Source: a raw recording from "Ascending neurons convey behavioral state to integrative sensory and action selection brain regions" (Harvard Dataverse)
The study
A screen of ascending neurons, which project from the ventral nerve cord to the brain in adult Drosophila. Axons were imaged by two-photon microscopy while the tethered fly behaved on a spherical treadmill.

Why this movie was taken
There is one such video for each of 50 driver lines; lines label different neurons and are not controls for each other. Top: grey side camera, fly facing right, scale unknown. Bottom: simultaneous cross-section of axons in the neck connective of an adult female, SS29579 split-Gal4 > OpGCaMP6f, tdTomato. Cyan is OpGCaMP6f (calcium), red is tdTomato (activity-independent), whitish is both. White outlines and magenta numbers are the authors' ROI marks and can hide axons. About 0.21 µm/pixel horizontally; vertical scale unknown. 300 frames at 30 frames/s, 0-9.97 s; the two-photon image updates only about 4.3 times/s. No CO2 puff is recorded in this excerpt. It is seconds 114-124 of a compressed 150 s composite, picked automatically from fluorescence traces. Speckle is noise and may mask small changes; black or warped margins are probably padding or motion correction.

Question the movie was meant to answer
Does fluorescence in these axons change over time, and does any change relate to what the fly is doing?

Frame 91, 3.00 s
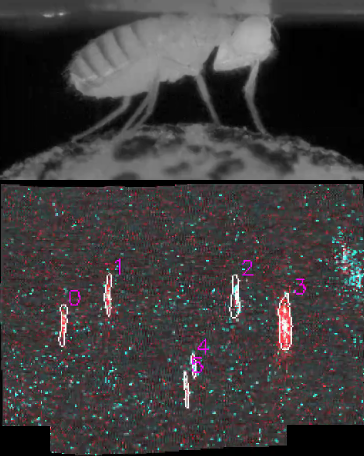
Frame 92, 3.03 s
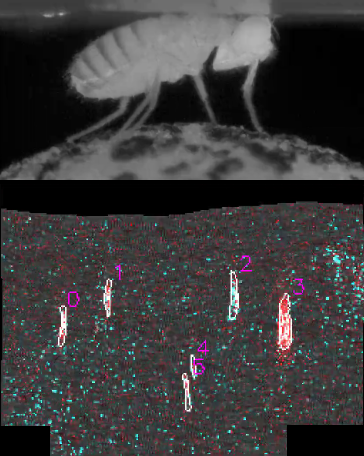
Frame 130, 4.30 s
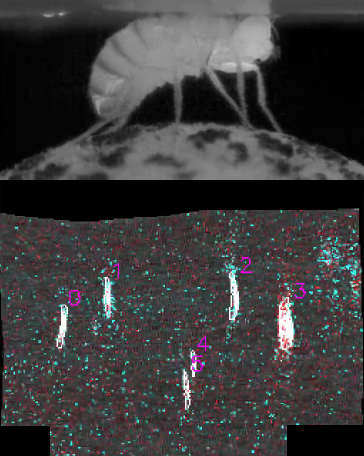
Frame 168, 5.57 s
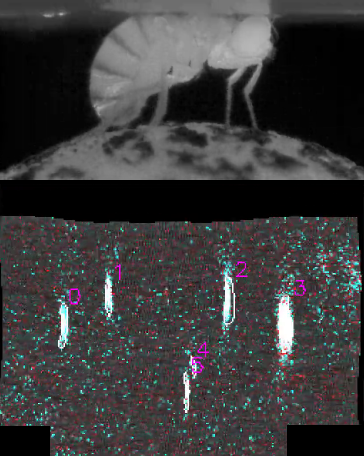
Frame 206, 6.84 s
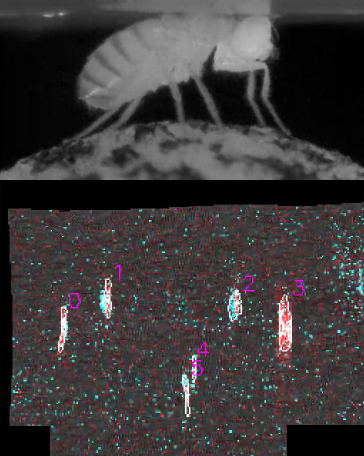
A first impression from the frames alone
Axonal calcium follows abdominal flexion more closely than stepping. Frames: the abdomen curls from about 3.1 s. OpGCaMP6f rises in axons 1 and 3 by about 3.3 s, and axon 3 is almost fully overlapped while the abdomen is tightly curled (about 4.7-5.77 s). The signal falls as the abdomen extends (5.6-6.4 s), although vigorous stepping and turning continue to about 6.85 s. Knowledge: ascending neurons can carry abdominal or postural feedback, or motor copies. Inference: these axons may report abdominal posture or drive, or a bout state that includes it. A pure walking signal should not fall during fast stepping. There is only one bout, and turn direction also reverses as the abdomen unbends.

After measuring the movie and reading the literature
Walking-linked nerve signal peaks while abdomen is curled
In one fly and one burst of movement, the activity of four nerve fibres running to the brain matched the curl of the abdomen better than leg or turning speed, but not reliably better than simply being in a walking bout.

The tests that would decide this could not be run: only one 10 s excerpt of one SS29579 fly was available, with one bout and four usable axons. The test against a plain walking-bout state was run and did not separate it from abdominal curl.

The fly rests, sets off at about 3.0 s while curling its abdomen, turns right then left, nearly stops for half a second with the abdomen curled (4.93-5.40 s), then spins fast to the right until about 6.85 s as the abdomen straightens. Calcium rises from about 3.2 s, peaks around 4.4-4.9 s and is near baseline by about 7.7 s.

The first reader was right that the signal falls during vigorous stepping. In the fastest movement of the excerpt the mean drops from 0.76 to 0.18 of peak. In the stop, axon 3 holds 0.85-0.90 of peak and calcium exceeds the late turn in 3 of 4 axons; axon 1 is equal. Curl fits better than leg motion or yaw speed in 4 of 4 axons. Against bout state it leads in 3 of 4, never convincingly, and axon 1 goes the other way. With slow kernels locomotor variables reach 0.80-0.90 and curl adds about 1%; a slow walking model also accounts for the mean level in the stop. Curl dips near 3.8 s while calcium climbs, calcium rebounds at 7.0 s after movement ends, and axon 2 follows turn direction within the bout better than curl.

Could processing have made this? The excerpt was picked from fluorescence traces, which favours large events. The 4.3 Hz scan blurs timing and leaves two scans in the stop. Clipping flattens axon 3's peak, though its unclipped halo agrees; part of the halo's step at 5.83 s is shared by red. A single cross-section can move in depth: red drifts in axons 0 and 2, but not upward in axon 1. These cannot readily produce the rise and fall, but could distort the plateau.

The nearest paper is the source, PMC10076225: SS29579 are 'walk ANs', well explained by walking epochs, with bilateral T2 neurites. I found no abdominal analysis of this line there, nor in searches. Other lines are not replicates; in SS41605 the abdomen is bent throughout and calcium follows leg motion.

Seen: calcium in this bout does not scale with leg or turning speed. Untested: the cause. A known walking signal that fades within the bout is likeliest (50%); abdominal flexion remains live (27%). The deposited traces, regressed on abdominal angle across all SS29579 trials, would decide.

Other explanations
1. Abdominal flexion, proprioceptive or motor copy (about 27%).
For: best single regressor in axons 0 and 3; fall during the fast spin as the abdomen straightens; axon 3 at 0.90 and 0.85 in the stop (clipped, but halo agrees).
Against: not significant against bout state; axon 1 contrary; curl dip near 3.8 s without calcium dip; advantage vanishes with slow kernels; the neurons innervate T2 and the screen excluded ANs with major abdominal-ganglion innervation.

2. Another posture or force that goes with curl, such as folded hindlegs or pushing (about 10%). For: hindlegs are folded under the abdomen in the stop. Against: nothing measured either way.

3. Turn direction (about 7%). For: within the bout signed yaw correlates at -0.35, -0.35, -0.67, -0.55 in axons 0-3, and the late fall is a right turn. Against: calcium also rises during the first right turn; over the excerpt signed yaw R2 is at most 0.11; the stop has no yaw; the authors describe walk AN pairs as synchronous.

4. Motion, focus or clipping (about 6%). For: tissue shifts with the bout, axon 3 is clipped, red drifts in axons 0 and 2 and in the halo. Against: axon 1 red does not rise (32 at rest, 31 mid walk) while its green goes 17 to 42; image shift outlasts the calcium.

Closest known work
PMC10076225 (opened, nearest): same line; whether Fig. 5 uses this fly and trial is unverified. Same: calcium rises with walking. Left as possibly new: within one bout calcium does not scale with leg or turning speed and covaries with abdominal curl.
PMC6197219 (opened by keyword): imaging of ascending and descending neurons in behaving flies; the abdomen was glued to the stage; no abdominal encoding in the passages returned.
PMC12222017 (opened by keyword): connectome; the abdomen passages concern descending neuron DNa12; no SS29579 passage returned.
PMC8039156 (abstract only): cricket abdominal ascending signals and gait, by cutting connectives.
PMC10168698 (abstract only): brain-wide activity with walking bouts.
PMC9605690 (abstract only): descending populations in tethered flies.

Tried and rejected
Axon 3 side flanks as an unclipped readout gave only noise. Leg motion, ball speed, yaw speed and signed yaw as sole drivers over the excerpt fit poorly. Onset transient (first 1 s): R2 0.78 but needs decay 1.7-2.2 s, beyond the authors' range (half-life 0.2-0.95 s). The a check 'pause' average was dropped as stop evidence because two of its four scans precede the stop; it gave 4 of 4 axons above the late turn, the strict stop gives 3 of 4. Ball fits are unreliable near 4.2 s (correlation down to 0.3). Lags 0, 4 and 7 frames tried: curl stays ahead of bout state in axons 0 and 3 and the mean, with shrinking margins.

